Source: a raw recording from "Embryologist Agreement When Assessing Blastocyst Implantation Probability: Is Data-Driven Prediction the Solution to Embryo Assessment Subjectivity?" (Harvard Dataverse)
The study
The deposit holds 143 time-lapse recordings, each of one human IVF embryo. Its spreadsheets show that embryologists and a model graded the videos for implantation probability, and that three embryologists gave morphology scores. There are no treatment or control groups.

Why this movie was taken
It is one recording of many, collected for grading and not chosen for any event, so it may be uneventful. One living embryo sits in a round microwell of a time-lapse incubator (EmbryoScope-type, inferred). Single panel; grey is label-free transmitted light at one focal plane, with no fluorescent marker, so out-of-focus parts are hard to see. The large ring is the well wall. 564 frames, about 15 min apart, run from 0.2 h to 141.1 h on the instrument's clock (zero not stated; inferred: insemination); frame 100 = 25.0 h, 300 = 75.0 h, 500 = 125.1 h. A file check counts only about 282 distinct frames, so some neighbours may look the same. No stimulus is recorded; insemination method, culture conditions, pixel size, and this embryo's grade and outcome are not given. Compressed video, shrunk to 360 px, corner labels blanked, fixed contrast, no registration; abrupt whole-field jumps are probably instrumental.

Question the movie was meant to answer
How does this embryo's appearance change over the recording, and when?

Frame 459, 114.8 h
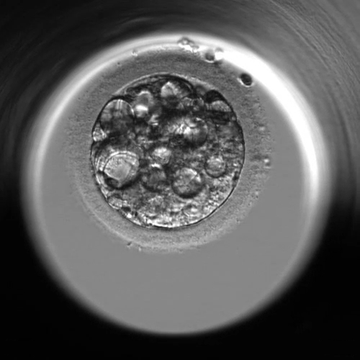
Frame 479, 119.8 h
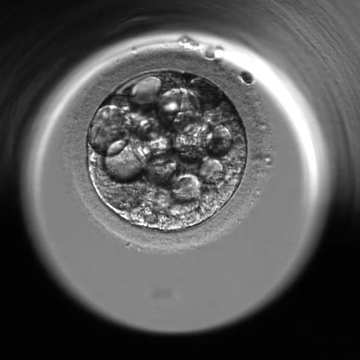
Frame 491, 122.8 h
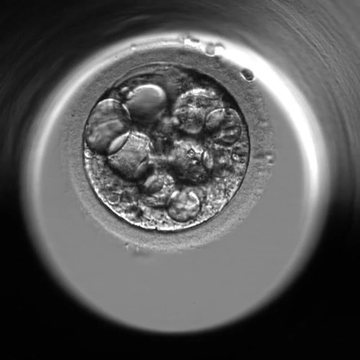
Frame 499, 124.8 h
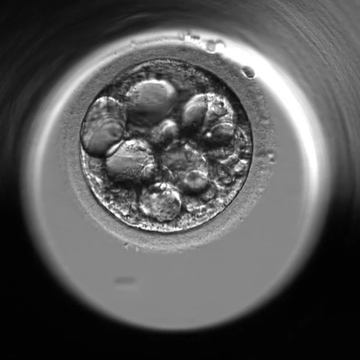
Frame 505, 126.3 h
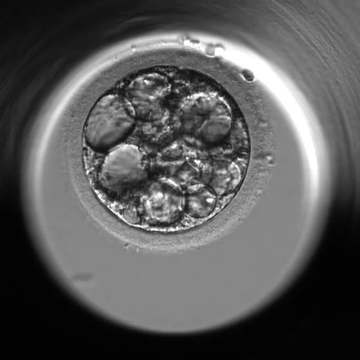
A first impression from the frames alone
The embryo expands with many separate fluid compartments instead of one clear blastocoel. Seen: many rounded compartments coexist from about 114.8 h. Some lose their dividing walls (133.1 to 133.6 h, 140.1 to 140.6 h), but a sharply closed sphere remains at 140.8 h, when the embryo is greatly expanded. Known: early mammalian embryos can open many small fluid gaps that coarsen into one cavity. Inference: here coarsening is very slow or blocked, either because the pockets are membrane-bound vacuoles or because several polarized cell groups each seal a lumen. The size and persistence of the chambers make this more than an ordinary delay.

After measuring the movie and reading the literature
Embryo swells with many separate fluid bubbles
Instead of showing one clear central cavity, this one human embryo swelled for about a day while filled with many round, clear bubbles; three followed from their start arose in or beside single edge cells, two bubbles later opened into one space, and one stayed closed to the end.

What cannot be tested comes first: this is one embryo in one focal plane without a membrane dye, so no image here proves whether a given sphere lies inside a cell. A single plane can also hide connections between chambers or make a cell in front of a cavity look like a compartment.

Within that limit, the first reader's observation stands. From about 112 h the embryo's interior held many round, sharply bounded spheres while it swelled from about 148 to 197 px. Twenty-five of 35 hand-seeded circle fits beat the best random fit in their frame and ten did not. One of the two claimed wall losses, at 133 h, is clear; the other, at 140 h, may be refocusing. One sphere is still closed in the last frame.

Three spheres were followed to their start. The earliest, at 94-96 h, sits inside one rounded blastomere and comes to fill much of it, but it fades by about 105 h and is not shown to become a later chamber. A second arises near the left edge and a third in a bulging edge cell; both persist into the chambered stage. This favours vacuoles inside cells, the first of the reader's two options, but most spheres have no traced origin.

Other evidence is mixed. Outlines look circular, whereas intercellular pockets in TWCJ_1446 look angular and mostly join within about 10 h; shape was judged by eye. In the single partial collapse, around 135 h, one space emptied while spheres remained elsewhere, but the picture changed too much to match them individually. Two large chambers opening into each other suits either option. None of three other movies shows the pattern, but all stop near 118 h, and an automatic counter, which failed its positive check, marked more circles in two controls than here.

I put 65% on mostly intracellular vacuoles before about 130 h, 20% on separate extracellular lumens and 12% on cells lying before one cavity. 'Slow or blocked coarsening' is therefore not established.

The nearest paper opened, PMC9627164, reports Day 3-4 vacuoles in 796 of 5,703 human embryos, with comparable numbers and sizes. This is a striking case of a known kind. What remains is its day-long course and a resemblance to mouse single-celled embryos that inflate vacuoles at blastocoel time. That the human embryo pumped blastocoel fluid into cells and released it later is a hypothesis, untested here. The record does not mention it; the source paper was not found. The incubator's other focal planes would be the direct test.

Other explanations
1. Several extracellular lumens, sealed from each other and joining slowly (the reader's second option): about 20%. For: early cavities are multifocal in mouse; two chambers did open into each other; most spheres have no traced origin. Against: spheres seen in or beside single edge cells, circular outlines, and about 20 h of coexistence before the first clear wall loss, versus 2-3 h coalescence in mouse and roughly 10 h in TWCJ_1446.
2. One continuous cavity with swollen cells or fragments in front of it: about 12%. For: GLPD_224 looks like this, and the closed sphere at frame 564 may be such a cell. Against: before about 130 h the spheres lie in granular cell mass with no clear surrounding cavity in this plane, and two opened into each other.
3. Focus change, splice or compression as the cause: under 3%, since spheres persist over many frames and no adjacent duplicates were found. Focus may still create single apparent openings or closings.
4. Dying, swelling cells: may explain some spheres; the whole embryo, however, re-expands after partial collapse to 220 px. Not tested.

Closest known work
Nearest: PMC9627164 (opened; not to the end). Time-lapse of 5,703 human embryos; vacuoles first seen on Day 3-4 in 796 (13.95%), up to 11-30 per embryo and up to 86 um, half reaching blastocyst. Same: round inclusions from Day 4 in a human embryo that goes on to expand; number and size are within its range. Left as new: only the detailed Day 5-6 course in one embryo (persistence, one opening, partial collapse); in the parts read I found no such course.
PMC8096435 (opened in passages): mouse Myh9/Myh10 mutants and fused single-celled embryos inflate vacuoles, up to blastocoel size, at blastocoel time. Same timing and appearance; differs in being mouse, engineered and single-celled.
PMC13287814 (opened in passages): human blastoid trophectoderm has vacuoles of several microns that depend on V-ATPase; ours are tens of microns.
PMC6912163 (opened in passages): mouse vesicles secreted between cells, coalescing in 2-3 h. PMC8445475 (opened in passages): theory of many lumens coarsening to one.
PMC10366360 (opened in passages): cytoplasmic strings in human blastocysts, not closed spheres.
Ebner et al. on vacuole timing is cited in PMC9627164; not opened.

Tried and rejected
A blind circle counter used misplaced search regions in the main movie, missed obvious spheres (0 found at 529, 555 and 563) and marked 8 circles in control GLPD_224 and 6 in TWCJ_1446, more than in any main-movie frame (at most 5). Taken at face value it speaks against the contrast with controls; it failed its positive check and was discarded, so the contrast rests on inspection. Ten of 35 seeded fits did not beat the random maximum. No chamber-number curve, outline-shape measure or sphere-by-sphere tracking through the collapse was made; they are missing tests. The background note of about 282 distinct frames was not reproduced as identical neighbours.

